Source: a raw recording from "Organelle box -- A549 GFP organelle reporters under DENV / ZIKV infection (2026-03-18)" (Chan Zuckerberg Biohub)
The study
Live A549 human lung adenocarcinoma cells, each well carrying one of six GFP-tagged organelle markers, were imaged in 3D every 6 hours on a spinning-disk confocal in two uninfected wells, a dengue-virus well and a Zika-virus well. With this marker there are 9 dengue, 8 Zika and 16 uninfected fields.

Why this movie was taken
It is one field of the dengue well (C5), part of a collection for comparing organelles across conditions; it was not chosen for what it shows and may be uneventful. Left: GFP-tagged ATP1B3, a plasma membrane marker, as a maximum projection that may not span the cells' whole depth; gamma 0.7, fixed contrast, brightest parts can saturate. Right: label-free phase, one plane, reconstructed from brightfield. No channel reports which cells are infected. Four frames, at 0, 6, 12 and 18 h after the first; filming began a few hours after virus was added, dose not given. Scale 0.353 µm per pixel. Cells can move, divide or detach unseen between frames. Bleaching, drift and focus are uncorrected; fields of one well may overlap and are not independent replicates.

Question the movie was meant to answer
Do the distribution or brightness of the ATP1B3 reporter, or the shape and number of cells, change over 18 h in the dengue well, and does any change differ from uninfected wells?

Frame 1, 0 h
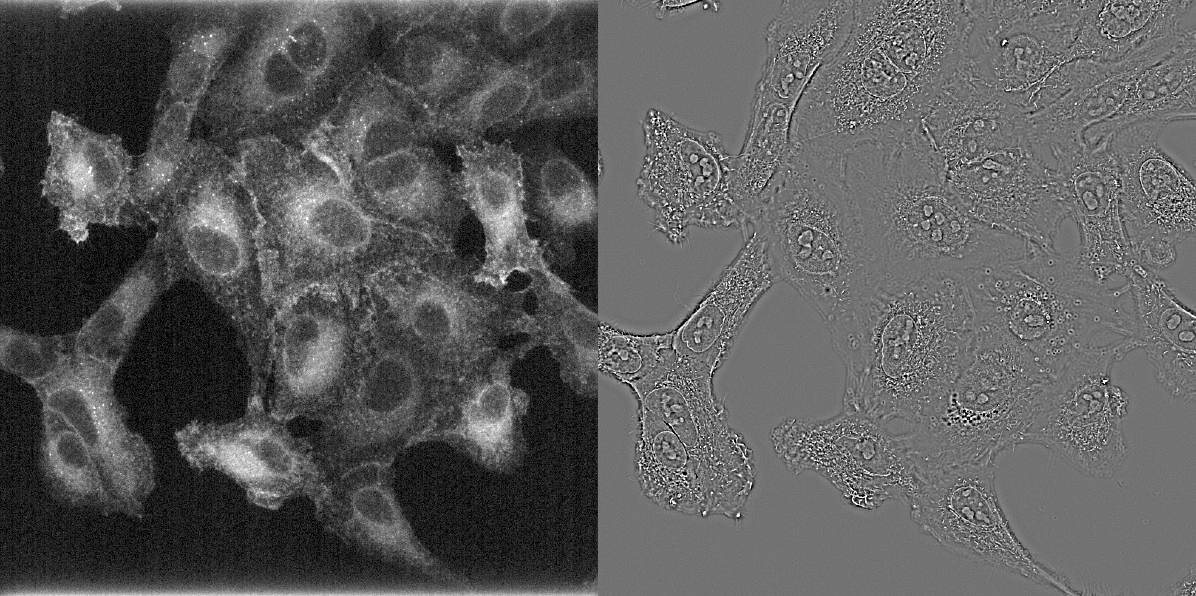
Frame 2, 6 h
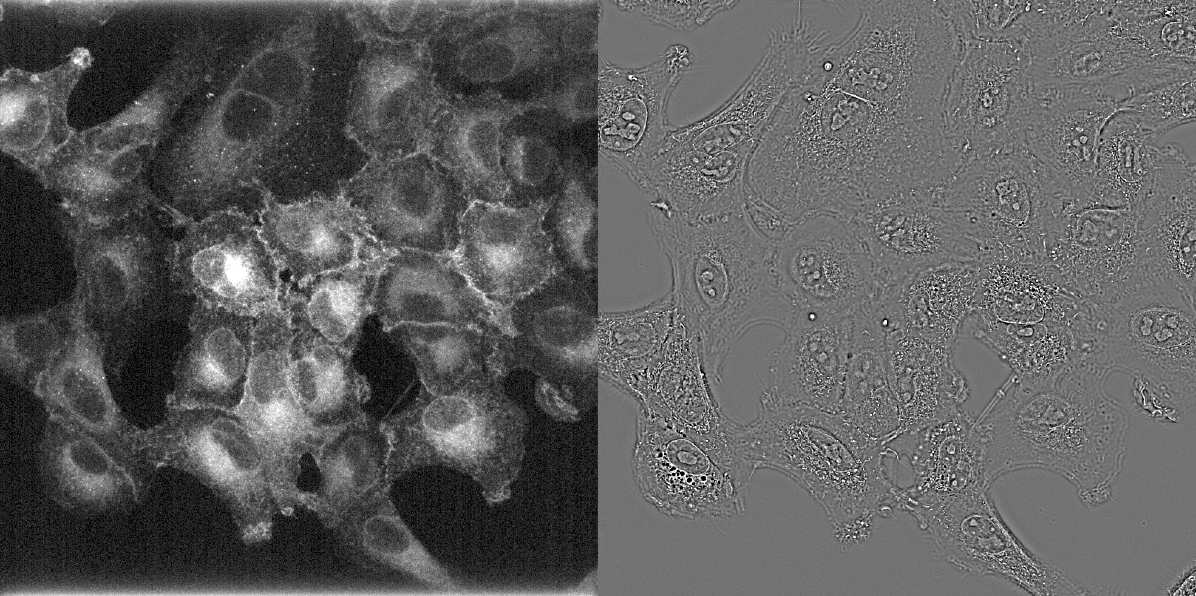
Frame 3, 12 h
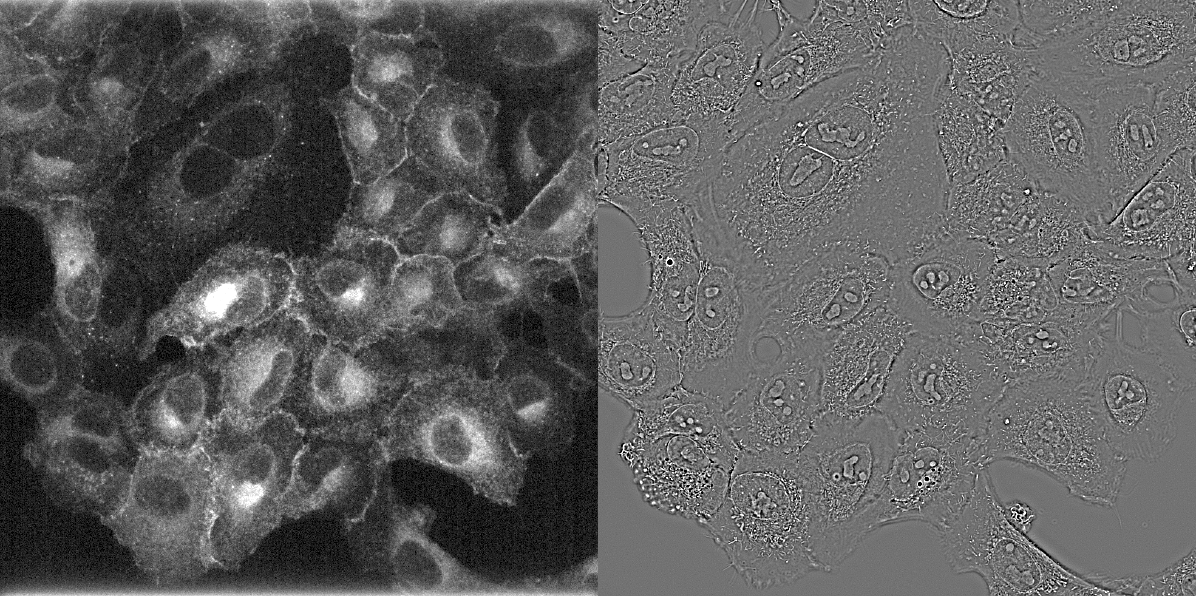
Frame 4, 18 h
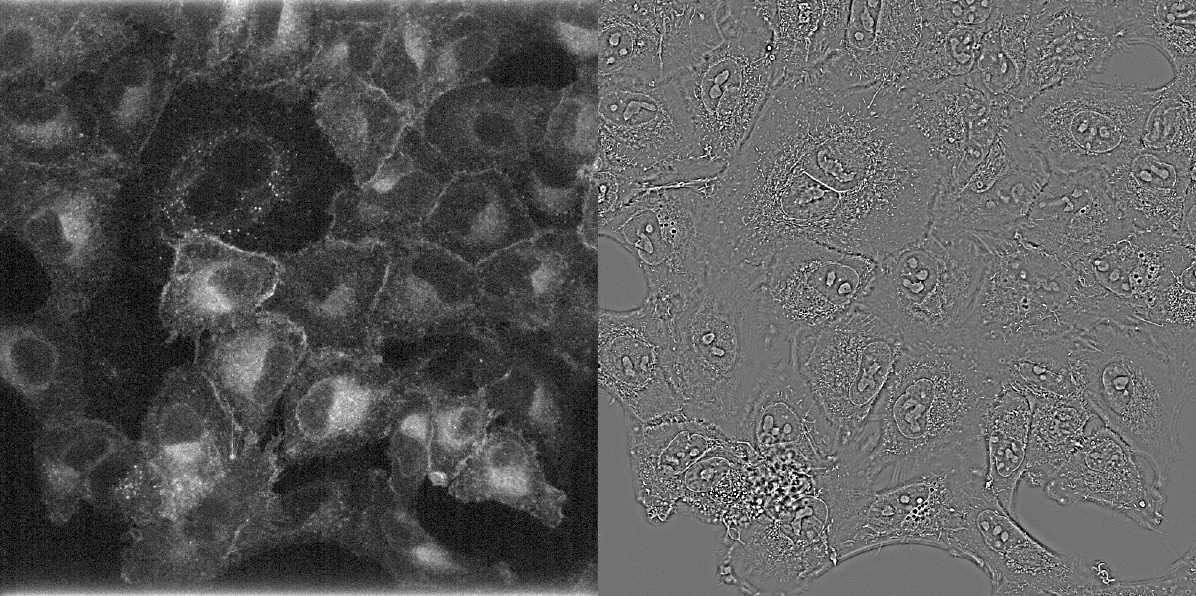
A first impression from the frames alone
ATP1B3 gathers from a diffuse perinuclear pool into one juxtanuclear patch per cell. Seen: compact patches are rare at 0 h, mark about a dozen cells at 6 h and about 20 at 12 h, and many persist at 18 h. The earlier counts put three dengue fields well above three uninfected fields at 12 h (18 to 21 against 3 to 6), including dengue fields of similar cell cover. Known: dengue and Zika gather ER into perinuclear replication compartments (PMC10754076). Inference: ER-held reporter may be swept in, or cargo may be held in an enlarged Golgi or recycling compartment. Infection is unmarked and all dengue fields share one well.

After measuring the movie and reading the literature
Sodium-pump reporter compacts beside nucleus in virus wells
In three fields from one dengue and one Zika well, the glow of a tagged sodium-pump subunit around the nucleus was more often confined to a small compact patch by 12 to 18 hours (117 of 194 bright pools) than in three uninfected fields (40 of 168), but which cells were infected is not known.

Not testable here, and needed for the cause: a marker of infection, ER and Golgi markers in the same cells, optical sections, and more than one well per virus.

ATP1B3 is a Na,K-ATPase beta subunit that should reach the plasma membrane, yet much reporter in these A549 cells lies around the nucleus and on the nuclear envelope, suggesting that part is ER-held (inference).

The pattern is real at the level of fields. In the main dengue movie the glow is broad at 0 h, and by 12 and 18 h many cells have a compact patch against the nucleus. With display gamma undone, 117 of 194 contrasted pools in three virus fields were no larger than 110 um2 at 12-18 h, against 40 of 168 in three uninfected fields; at 0 h the counts were 11/64 and 21/65. Median size of the top 15 pools fell to 61-105 um2 in virus fields and stayed at 136-154 um2 in uninfected ones, without overlap under seven settings or after brightness matching. Shuffled tiles gave 24/72 against 4/72 after 0 h. With three fields a side and one well per virus, this is consistency and not statistical proof.

Several results limit it. Uninfected cells have patches too. Virus fields began with larger pools. At 6 h the fields overlap. Only one of three followed dengue cells ended much smaller, so shrinkage inside single cells is not established. 'Gathers' also claims too much: peak brightness does not rise overall, surroundings dim, and mean cell signal falls 31-37 % in virus fields against 11-17 % in uninfected.

Could processing cause it? Crowding, blur, uniform dimming and gamma do not. A maximum projection can brighten tall regions, and this cannot be excluded without sections, though the same projection served all wells.

The likeliest cause is the known flavivirus concentration of ER near the nucleus, filmed with an ER marker in Zika-infected cells and reported for dengue (PMC10754076). Timing fits. Against it, published ER clusters grow and ER signal rises, while here pools shrink and signal falls. The main rival is a Golgi or recycling pool, enlarged or unmasked. Na,K-ATPase beta can be retained in stressed alveolar cells' ER, so either route is plausible.

No paper accompanies the record, and I found no report of ATP1B3 relocalising in dengue or Zika infection. What is new is the reporter and cell type; the kind of change is known. Staining for dsRNA or NS3 with calnexin, GM130 and surface ATP1B3 would decide.

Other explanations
1) Golgi or recycling-compartment pool, enlarged by held cargo or merely unmasked as ER and peripheral reporter fades (about 28 %). For: juxtanuclear, usually one per cell; surround dims while peak hardly rises; reporter loss is greater in virus fields. Against: pools dimmed to 60 % with added noise stay at 146 um2, but that dims patch and surround alike, so it does not test selective fading. Not excluded.
2) Well or plate-position effect, or general stress (about 12 %). For: one well per virus; 0 h baseline already differs in the opposite direction. Against: two virus wells agree, two uninfected wells agree.
3) Crowding or cell shape, including taller or rounder cells in a maximum projection (about 3 %). Against crowding: DENV5 at 0 h, 68 % cover, 148 um2; uninfected2_0 at 18 h, 78 %, 149 um2; ZIKV3 at 12 h, 65 %, 105 um2. Height itself is not testable.
4) Focus, display or bleaching artefact (about 2 %). Against: blurring leaves 100-103 um2; contrast is fixed and shared; brightness-matched pools still separate. Some late virus frames have a higher high-frequency index (DENV5 0.189, uninfected at most 0.165).

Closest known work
Nearest, opened in passages: PMC10754076. Live imaging of Zika-infected HeLa cells shows host ER concentrating into perinuclear main replication compartments with dsRNA, from about 16 h; dengue also reported. Same: perinuclear compaction with both viruses. Differs: dedicated ER marker, infection confirmed, clusters grow. Left as new: the pattern in a Na,K-ATPase beta3 reporter in A549, with shrinking pools and falling total signal.
PMC9640912, opened in passages: live dengue-infected U2OS cells with an ER reporter show rising perinuclear ER signal over about 20 h, absent in mock. Differs: signal rises there, falls here.
PMC7073107, opened in passages: Na,K-ATPase beta retained in the ER of alveolar cells (A549 in parts) under high CO2, with less at the surface. Differs: no virus, no patch.
PMC7363852, opened in passages: Na,K-ATPase inhibitors block Zika replication; those passages show no pump relocalisation.
PMC5915449 and PMC8435300, not opened (abstracts): perinuclear Zika factories by EM, the latter with Golgi barely visible.

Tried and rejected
Difference-of-Gaussians peak counts did not separate conditions at lower thresholds because edges and ruffles score; the strictest only hinted at it. Edge sharpness did not separate conditions. Half-height area did, over seven settings and four further selections. Tracking was possible for few cells and did not establish shrinkage within cells. Every cell was not counted; pools are detections and not cells, and a few are edges or duplicates in both groups.

